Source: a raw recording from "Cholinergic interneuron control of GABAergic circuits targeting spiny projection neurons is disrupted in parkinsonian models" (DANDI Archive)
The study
The authors compare striatal circuits in healthy mice and Parkinson's disease model mice, asking how cholinergic interneurons, which release acetylcholine, act on the GABAergic interneurons that regulate spiny projection neurons.

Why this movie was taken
It is one of many repeated trials collected to compare electrically evoked acetylcholine release in control and model mice. This is a control: a male wild-type C57BL/6 mouse (mouse 2, slice 1, field 1, trial 3), in a live 280 µm sagittal brain slice. Two-photon imaging (920 nm) shows GRAB-ACh3.0, a membrane sensor that brightens when it binds extracellular acetylcholine. Left: fluorescence, fixed linear contrast. Right: dF/F against the 3 s before the pulse, from -20% (black) to +150% (white), more heavily smoothed. The field is a disc 50 µm across; black corners and central dot are unscanned. The clip has 240 frames over 12.28 s, about 51 ms apart, smoothed over 3 frames, so timing is slightly blurred. One electrical pulse is logged at 4.95 s, from a bipolar electrode outside the field. Fine flicker is photon noise; motion and bleaching are uncorrected. The raw recording continues past the clip. Any drug in this trial is not specified here. The trial was not chosen for its content and may be uneventful.

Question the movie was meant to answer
Does sensor fluorescence change around a single electrical pulse in control striatum, and if so, when, where and for how long?

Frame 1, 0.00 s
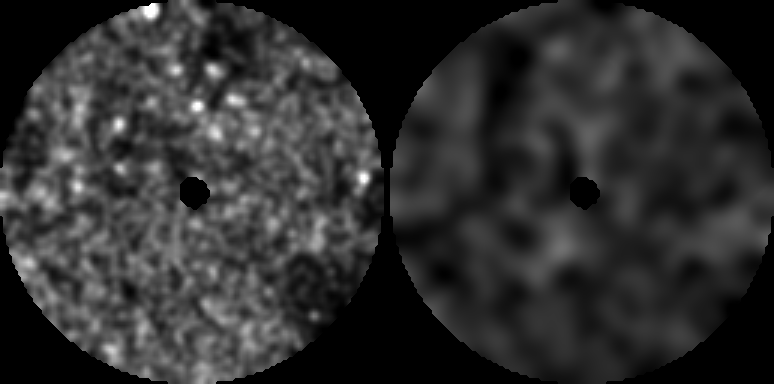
Striatal neuropil fills this 50 µm disc: a dense tangle of dendrites, axons and glial processes, with GRAB-ACh3.0 in cell membranes reporting the acetylcholine outside them. In striatum generally, cholinergic interneurons are only a few percent of the neurons, yet they supply most of the acetylcholine through very dense axonal arbors with release sites every few micrometres (PMC9142149). Many fire spontaneously even in slices, so some acetylcholine is normally present, while acetylcholinesterase clears it quickly and muscarinic autoreceptors restrain release. The transmitter acts on nicotinic and muscarinic receptors, including nicotinic receptors on GABAergic interneurons that regulate spiny projection neurons. The coming pulse should depolarize local axons together and test how much acetylcholine they release and how long it persists.

For now the tissue is unstimulated, almost 5 s before the pulse. Sensor-bearing membrane gives a fine-grained signal across the field; the darker rounded areas, clearest near the lower right edge, are probably cell bodies, whose interiors hold little membrane sensor. The few bright puncta could be sensor-rich membrane or autofluorescent material. The sensor signal starts about 8 to 9% above its dF/F reference level across the field, with patches that photon noise can explain, so no release site stands out. An offset this broad could be sensor not yet bleached or a higher acetylcholine tone, and one frame cannot say which.

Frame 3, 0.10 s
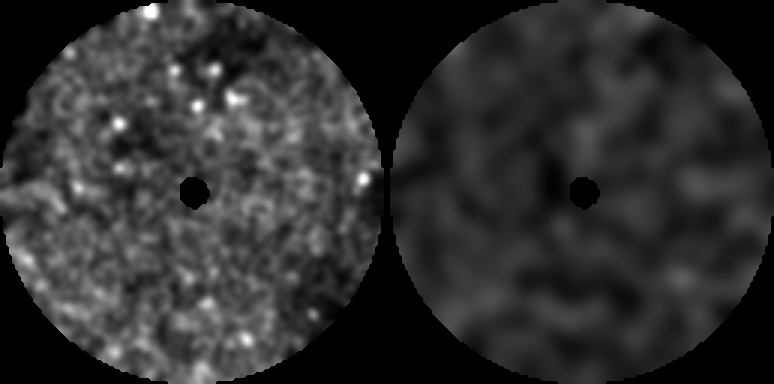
The unstimulated tissue shows no acetylcholine event over this tenth of a second. Faint dF/F patches shift or fade from frame to frame without growing or spreading, as photon noise would. The one just beside the unscanned centre lasts through the interval, but it stays weak and temporal smoothing makes neighbouring frames share data, so it is not good evidence of a local release site.

The bright puncta and the darker, probably somatic areas keep their places, which supports reading them as fixed structure rather than brief puffs of transmitter. Cholinergic axons here may still be releasing acetylcholine spontaneously. If so, release is either too small and scattered, with cholinesterase clearing it quickly, to rise above the noise, or steady enough to be part of the baseline. No coordinated release across the arbor is visible.

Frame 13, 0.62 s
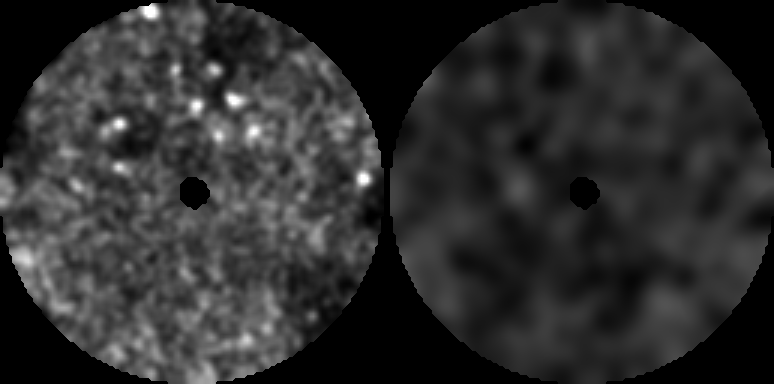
The striatal tissue shows no acetylcholine transient over this half second. Its sensor signal instead slips slowly everywhere, from about 8% to about 6 to 7% above the dF/F reference, which suits slight bleaching under the laser better than a transmitter event, although a small fall in acetylcholine tone would look the same. Weak dF/F patches appear in different places and are mostly gone a tenth of a second or so later. The patch beside the unscanned centre has not held either, and half a second is well beyond the 3-frame smoothing, so this supports reading it as noise.

Sensor kinetics strengthen that reading. In other control slices from this study, the GRAB-ACh3.0 signal takes roughly 0.15 to 0.3 s to halve after a pulse, as acetylcholine is cleared and unbinds. A sizeable local release should therefore leave a patch that fades in place over several frames, and none is seen. Spontaneous firing of cholinergic interneurons may still release transmitter in amounts too small to resolve here, or as a steady tone hidden in the baseline. The bright puncta and dark, probably somatic areas remain in place, so the tissue has not drifted noticeably.

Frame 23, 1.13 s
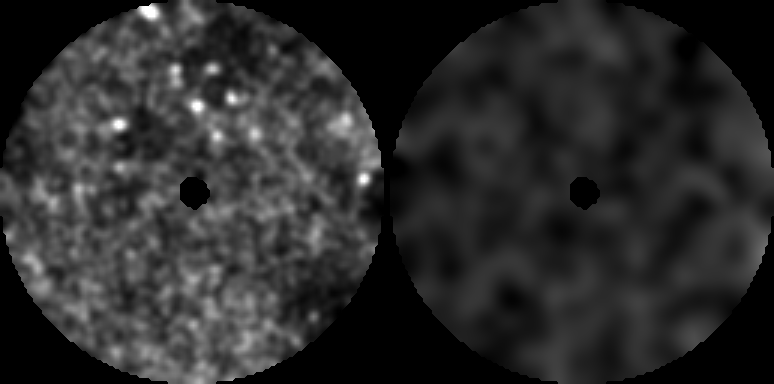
The striatal tissue still shows no acetylcholine transient by 1.13 s, but its sensor signal keeps slipping, from about 7% to about 4% above the dF/F reference. The slide is smooth and field-wide, so gradual bleaching explains it more simply than a release event; a slow fall in acetylcholine tone cannot be excluded. The most persistent local feature is a faint arc between the unscanned centre and one edge of the field, present from about 0.98 to 1.13 s. It is no stronger than the patches that come and go elsewhere, and it neither brightens steadily nor spreads, so noise remains the simplest reading, although a very small release cannot be excluded.

Several bright puncta vary in intensity while keeping their positions, and they have no matching rise in dF/F around them. Photon noise explains this better than transmitter release, which should also bind sensor on neighbouring membranes as acetylcholine diffuses. Any spontaneous cholinergic firing is therefore still not producing a resolvable field-wide rise; the baseline under the coming response is quiet but not flat.

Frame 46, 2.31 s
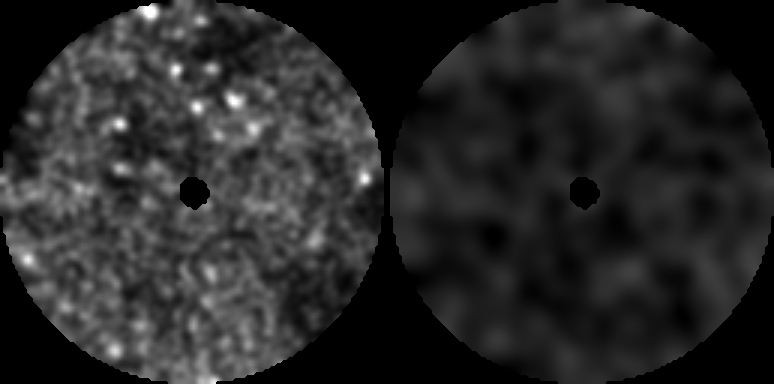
The striatal tissue shows no acetylcholine transient by 2.31 s, while its slow loss of sensor signal continues: the field falls from about 4% above the dF/F reference at 1.13 s to about 0% now, more than the roughly 1% flicker of the field average. A smooth decline shared by all the tissue, dark areas included, fits bleaching best, though a falling acetylcholine tone would look similar. The faint arc noted at 1.13 s is gone by 1.34 s, and a slightly stronger small patch near the unscanned centre at 1.54 s has vanished by 1.75 s. Neither fades in place over several tenths of a second, as a sizeable release would predict, so noise remains the better reading for both.

From about 1.95 s these frames also belong to the 3 s reference window, so a map hovering near zero is partly built in; only brief departures would now reveal spontaneous release. None is resolved, although scattered firing of cholinergic interneurons could still be releasing transmitter below this limit.

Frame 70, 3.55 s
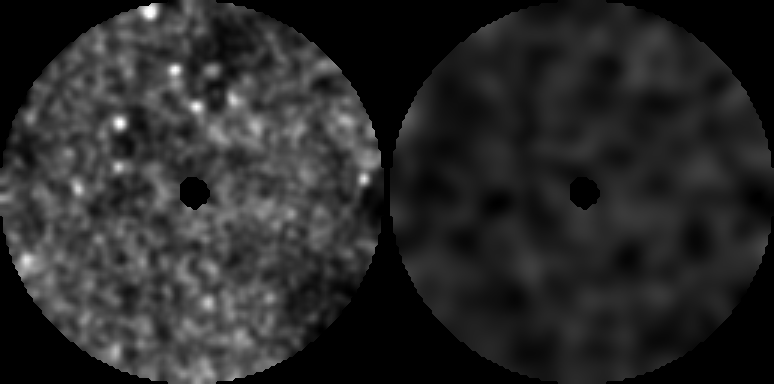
The striatal tissue is still unstimulated at 3.55 s, with no resolvable acetylcholine transient in the past 1.2 s. Some of the stronger dF/F patches appear at 2.52, 2.93 and 3.13 s near a dark, probably somatic area at the field's edge, but they shift position, do not build, and are gone by 3.34 to 3.55 s; one at least as strong flickers elsewhere at 3.13 s. Sensor signal is low in dark areas, so photon noise makes a proportionally larger dF/F change, and noise remains more likely than release.

In other slice work, control cholinergic interneurons fire spontaneously at about 2 to 3 spikes per second (PMC7380940). If those supplying this field do so here, they have probably fired several times by now. The flat map would then suggest that uncoordinated spikes release too little acetylcholine, cleared too quickly by cholinesterase, to resolve in one trial. The cells could also be quiet, and the movie cannot separate these possibilities.

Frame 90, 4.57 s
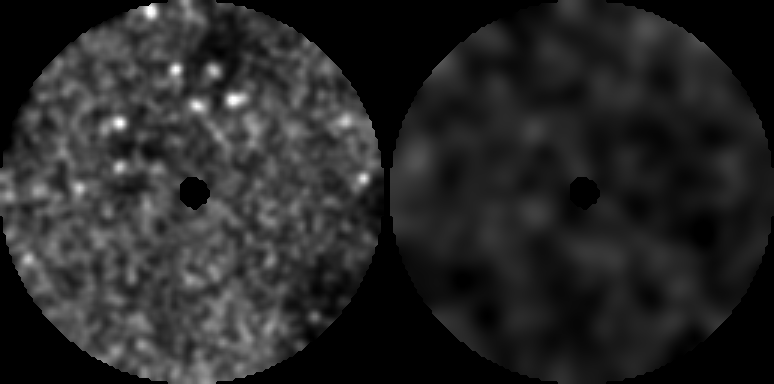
The striatal tissue reaches 4.57 s, about 0.4 s before the pulse, still unstimulated and with no resolvable acetylcholine transient. Weak dF/F rises and dips, including dips beside and below the unscanned centre at 4.42 s, are replaced by a different pattern at 4.57 s, as noise would be. One punctum near the dark, probably somatic area at the field's upper edge is brighter now, but it was also bright at 4.06 s and dimmer in between, and the surrounding membrane shows no dF/F rise.

This quiet stretch matters for what follows. In other slice work, cholinergic transmission onto spiny neurons weakens after a release and recovers within about 10 s (PMC5122907). No large release is visible here for over 4 s, so the terminals have probably recovered at least partly, but a volley before the clip, or ongoing tonic release acting through autoreceptors, could still be restraining them unseen.

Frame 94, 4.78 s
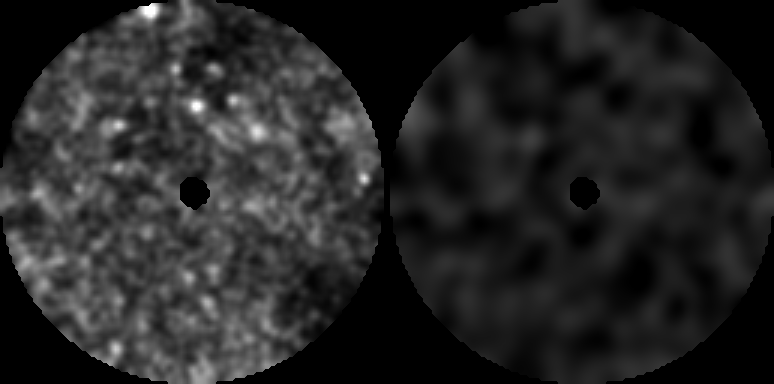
The striatal tissue is still unstimulated about 0.17 s before the pulse, with no resolvable acetylcholine transient. Weak dF/F patches at the field's edge and near the unscanned centre fade and reappear within about 0.1 to 0.2 s, rather than rising and decaying in place as sensor binding and unbinding would.

One punctum below the dark, probably somatic area at the upper edge brightens by 4.68 s and is dimming by 4.78 s, while several neighbouring puncta dim without moving. The dF/F map shows no matching rise around it, and acetylcholine should not brighten one small structure while dimming those nearby. The puncta vary independently of one another and no more than photon noise predicts, so they need neither release nor tissue movement to explain them. The 3-frame smoothing does not yet reach the pulse, so this remains a true pre-stimulus reference: any spontaneous cholinergic release is still unresolved or part of the steady baseline.

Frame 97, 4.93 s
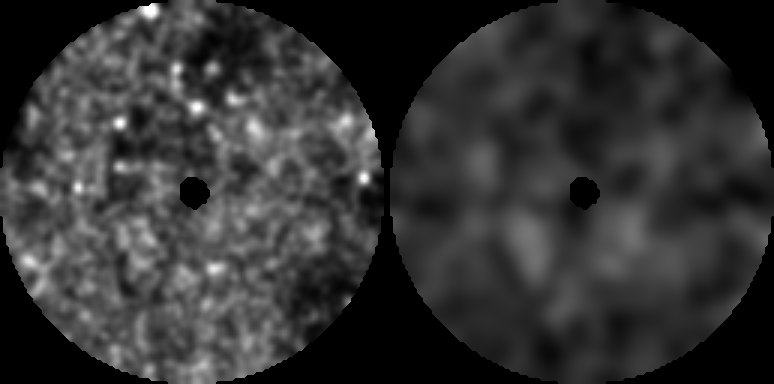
The striatal tissue is probably just starting to release acetylcholine in response to the pulse. Until 4.83 s it stays at baseline. By 4.93 s the sensor signal averages about 13% above reference, with the strongest patches on either side below the unscanned centre, and the finer neuropil there is brighter too. Earlier noise patches rose while others fell; this rise is broad, as expected if many cholinergic axons fire together and membranes throughout the neuropil bind acetylcholine.

The label precedes the 4.95 s pulse, but this frame spans the pulse and 3-frame smoothing mixes in the following frame, so this is not evidence of release before stimulation; the same blur explains the slight lift at 4.88 s.

Tissue nearer the centre leads the rim here. Other control fields show the same lead of part of a frame, so the order in which the disc is scanned probably creates it, not acetylcholine spreading outward. The dark, probably somatic areas stay dark. The two patches could reflect axon or sensor density as well as scan timing and noise, so they cannot yet be called release sites. Only continued growth would confirm an evoked response.

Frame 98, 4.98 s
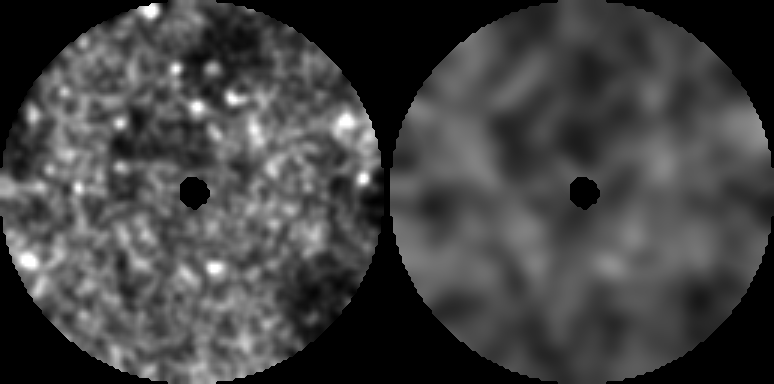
The striatal tissue is now responding to the pulse: cholinergic axons have probably fired together and released acetylcholine, and GRAB-ACh3.0 is binding it across most of the field. The sensor signal has jumped from about 13% to 31% above reference since 4.93 s and now includes much of the outer neuropil that was near baseline, which no earlier noise patch did. This supports the tentative reading at 4.93 s.

The patches on either side below the unscanned centre have grown too and still stand 30 to 40% above the field average, so release or sensor density may truly be higher there, although one trial cannot assign a release site. A near-simultaneous rise suits a dense arbor with many release points better than a wave spreading from one source; the rim has caught up, as expected if scan timing made the centre lead. The rise is smaller in and around the dark, probably somatic areas, where sensor membrane is sparse.

Release itself probably takes milliseconds; the slower climb likely reflects sensor binding, acetylcholine diffusion and frame smoothing. A single pulse also excites glutamatergic and dopaminergic axons, so some cholinergic firing could be indirect.

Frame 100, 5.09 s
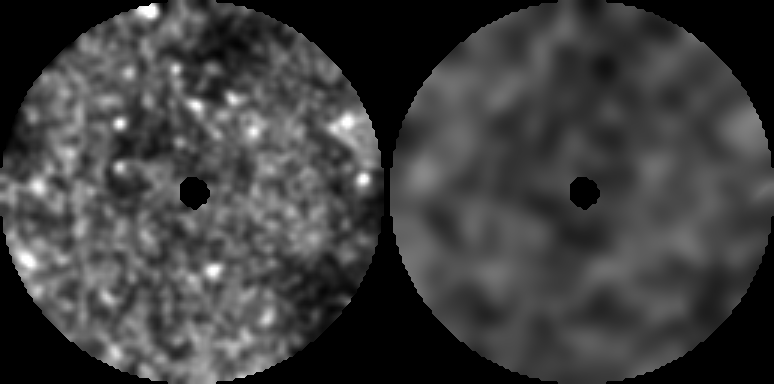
The tissue's acetylcholine response has peaked and begun to decline. The sensor signal grows slightly to about 35% above reference at 5.04 s, then drops to about 27% by 5.09 s, while most neuropil stays well above its pre-pulse level. Terminals have probably finished their brief synchronized release, so diffusion and cholinesterase now lower free acetylcholine while sensor molecules unbind more slowly.

Noise in the average over the whole field is only about 1%, so the drop is real, but one frame cannot establish the decay rate. Individual puncta dim or hold by photon chance, and the tissue keeps its place.

The signal falls on both sides of the field without a travelling front, as expected of a dense arbor. It is uneven, though: a patch around bright membrane near one edge stays about 25 percentage points above the field average, and the patches below the unscanned centre remain above it too. These contrasts exceed pre-pulse noise, so local release or sensor density may vary over a few micrometres, but repeated trials would be needed to show that they recur.

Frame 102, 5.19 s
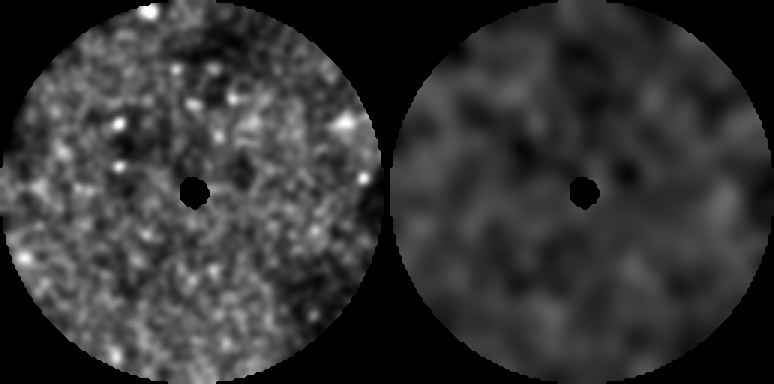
The tissue's acetylcholine response keeps declining. The sensor signal falls to about 19% above reference at 5.14 s and 14% at 5.19 s, extending the drop seen at 5.09 s, so about half of the peak is lost within 0.15 s. Much of the neuropil is still clearly above its pre-pulse level, so much sensor remains bound. With no sign of renewed release, cholinesterase and diffusion are probably removing the acetylcholine, and sensor unbinding limits how fast the signal can follow.

The patch around bright membrane near one edge fades more slowly than the rest, still about 30 to 40% above its own baseline. Denser axons, more sensor or slower clearance there could explain it; noise alone is less likely, since it has stayed high since 4.98 s. Another patch near the same edge first brightens at 5.14 to 5.19 s, too briefly to separate from noise. The deepest dips lie in or beside small dark areas flanking the unscanned centre, where sparse sensor makes dF/F noisy, so they need not mean acetylcholine below baseline.

The punctum below the centre dims sharply while two beside a dark area stay bright, but puncta this small vary by photon noise and do not alter the field-wide decay.

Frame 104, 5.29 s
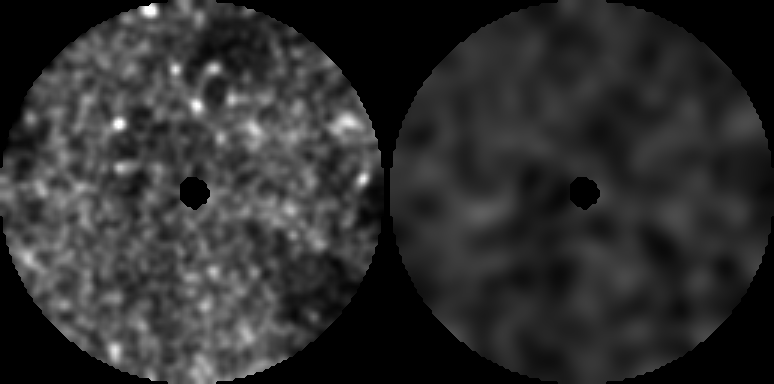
The tissue's acetylcholine response is largely over, about 0.34 s after the pulse, but not yet finished. The sensor signal falls to about 11% and then 8% above reference at 5.24 and 5.29 s, leaving roughly a quarter of the peak. The smooth fall over five frames makes real decay clear, with an exponential time constant near 0.2 s. In other striatal slices, inhibiting cholinesterase prolongs evoked GRAB-ACh3.0 signals without enlarging a single-pulse peak (PMC13449880), so cholinesterase has probably cleared most of the evoked acetylcholine here, with sensor unbinding trailing behind. Nearby nicotinic receptors therefore probably met a briefer pulse than this signal shows.

The patch around bright membrane near one edge is the slow exception, still about 25% above its baseline, and no second field-wide rise suggests renewed synchronized release. Muscarinic autoreceptors may now be restraining the terminals, but one pulse cannot test that.

The lower of two puncta beside a dark area dims while the upper stays bright. Such unmatched changes are the size photon noise predicts, so they cast little doubt on the decay.

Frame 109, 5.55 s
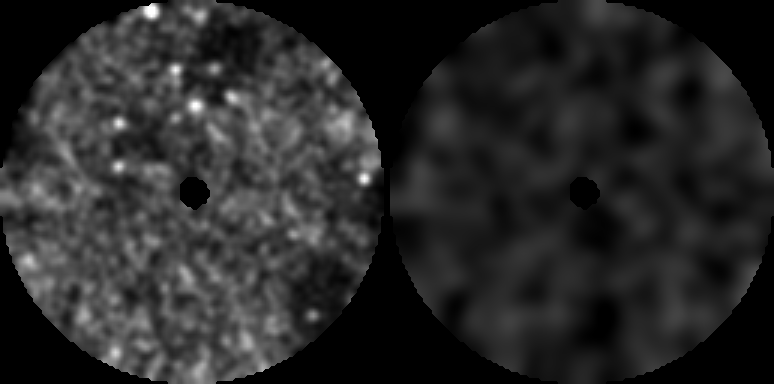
The tissue's evoked acetylcholine signal has now returned to about its pre-pulse level, roughly 0.6 s after the pulse. The signal is about 5% above reference at 5.34 s, lingers near 3% from 5.39 to 5.50 s and reaches about 1% at 5.55 s, so the last part of the decay is a shallow tail. A patch beside the unscanned centre lasts to about 5.39 s, and the one around bright membrane near the edge sinks into the noise by about 5.45 s. This fits cholinesterase having cleared the evoked acetylcholine and the last sensor molecules unbinding.

The lower punctum beside a dark area recovers by 5.50 s while its upper neighbour dims, and a punctum by the upper-edge, probably somatic area brightens at 5.39 s. Neuropil dF/F does not follow these changes, which are no larger than photon noise predicts.

Cholinergic interneurons can pause after synchronous activation in other work, which would lower tonic acetylcholine. The dips near the centre are too local and noisy to show that here.

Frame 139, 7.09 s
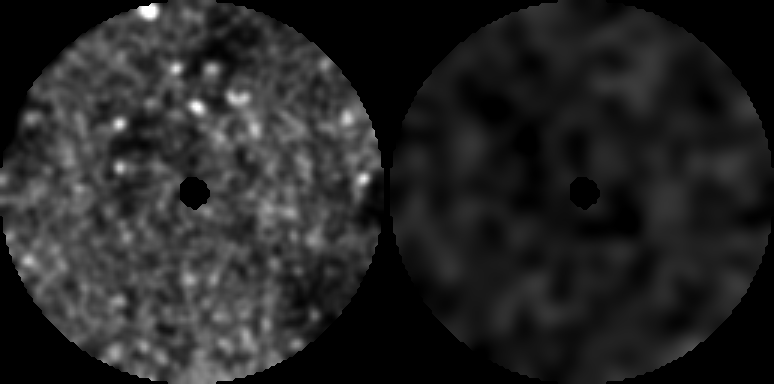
The striatal tissue shows no second acetylcholine release from 5.55 to 7.09 s. After the tail of the response ends near 5.6 s, the sensor signal only slides from about 1 to 2% below reference to about 3% below, continuing a slow loss already seen before the pulse; bleaching is its likeliest cause. The strongest dF/F patches, above the unscanned centre and near one edge at 5.81 s and beside the centre at 6.06 s, are each mostly gone about a quarter second later, with no clear fading remnant. Noise explains them best, although a small, local release could be missed.

In other work, cholinergic interneurons can pause and then fire a rebound after synchronous activation. A field-wide rebound of even a tenth of the evoked peak should stand out of the flicker here, and none does; a pause in tonic release would be hard to tell from slight bleaching. GABAergic interneurons excited through nicotinic receptors could inhibit spiny projection neurons beyond the acetylcholine pulse, but this sensor cannot report that.

The lower punctum beside a dark area nearly disappears by 6.83 s and returns at 7.09 s without a matching neuropil change, as photon noise allows.

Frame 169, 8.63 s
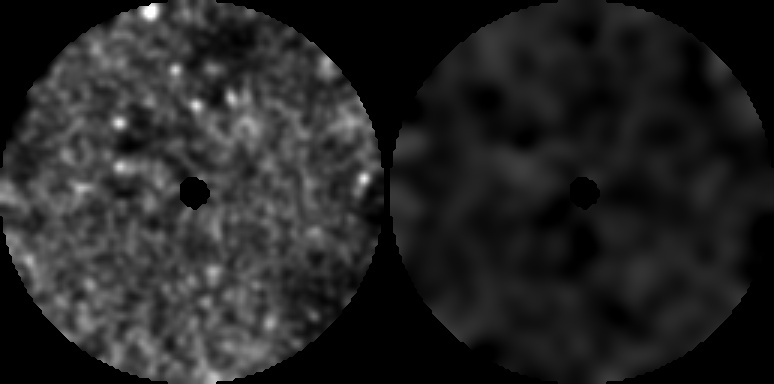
The striatal tissue shows no resolved late release through 8.63 s, about 3.7 s after the pulse. Its sensor signal drifts on to about 4% below reference, smoothly enough that bleaching is likelier than a change in release. The strongest dF/F patch, beside the unscanned centre at 7.86 s, has a faint forerunner nearby at 7.60 s but is gone by 8.12 s. Sensor unbinding could have nearly erased a small release over that quarter second, so one cannot be excluded, but the patch stays local and weak, and noise is the simpler reading.

A quiet field need not mean the terminals have fully recovered. In cholinergic terminals generally, cholinesterase splits acetylcholine, and the choline is taken back up, resynthesized into transmitter and repackaged into vesicles. That recycling and any lingering release depression are invisible to this sensor, and only a second pulse would test them.

Puncta near the dark, probably somatic areas still dim and return in place without matching neuropil changes, so they give no evidence of release.

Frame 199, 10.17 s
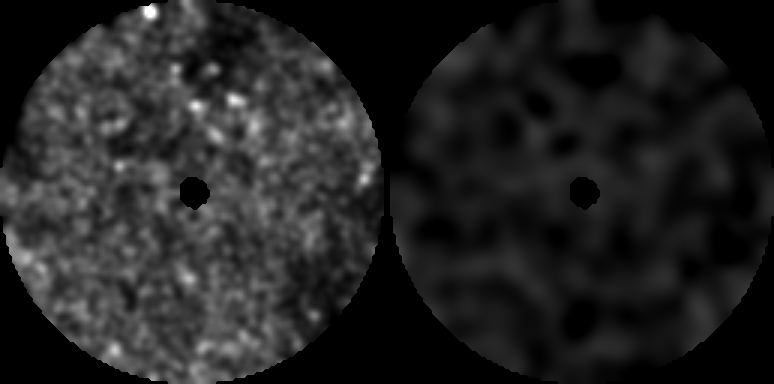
The striatal tissue shows no resolved late acetylcholine release through 10.17 s, about 5.2 s after the pulse. The strongest dF/F patches, at one edge of the field at 9.15 s and the opposite edge at 9.92 s, are each gone or nearly gone a quarter second later. They are isolated and lie where the signal is noisiest, so noise is the simpler reading, although a small release lasting less than that cannot be excluded.

The sensor signal has meanwhile slid to about 6% below reference. Other control trials show a similar slow loss of differing size, so bleaching is the likeliest cause, but it would also mask any small shift in acetylcholine tone. Downstream effects may last longer than the transmitter: in other work, muscarinic receptors act through G proteins and can alter spiny projection neuron excitability for seconds. This sensor reports only the acetylcholine, so such effects would be invisible here.

The upper punctum beside a dark area fades by 10.17 s without a matching field-wide change, which photon noise can explain.

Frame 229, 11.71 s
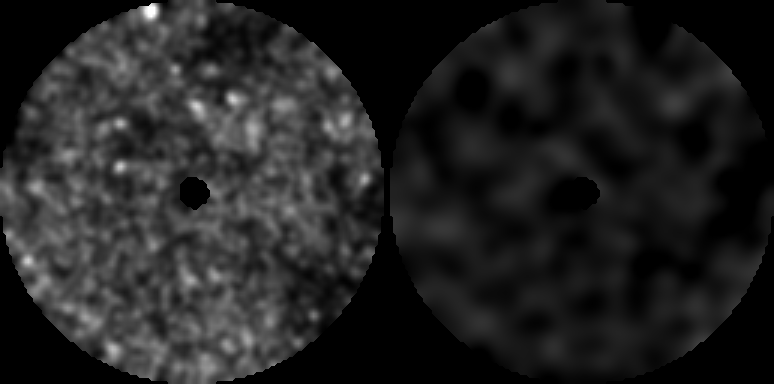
The striatal tissue shows no resolved late acetylcholine release through 11.71 s, almost 7 s after the pulse. Its sensor signal has levelled off at about 6 to 7% below reference. The strongest dF/F patch, at 10.69 s beside the dark, probably somatic area where sparse sensor makes dF/F noisy, is gone by 10.94 s. Weaker patches at 11.46 s have largely faded or rearranged by 11.71 s, so noise remains the simpler reading, although a small, brief release cannot be excluded.

The one field-wide rise so far therefore followed the pulse and lasted about 0.6 s. Cholinergic axons firing together probably outpaced cholinesterase briefly, whereas scattered spontaneous spikes probably do not raise acetylcholine enough to resolve here. A single trial cannot show how reliable that response is.

The upper punctum beside a dark area has returned in place, so its earlier fading was not a lasting change in the tissue.

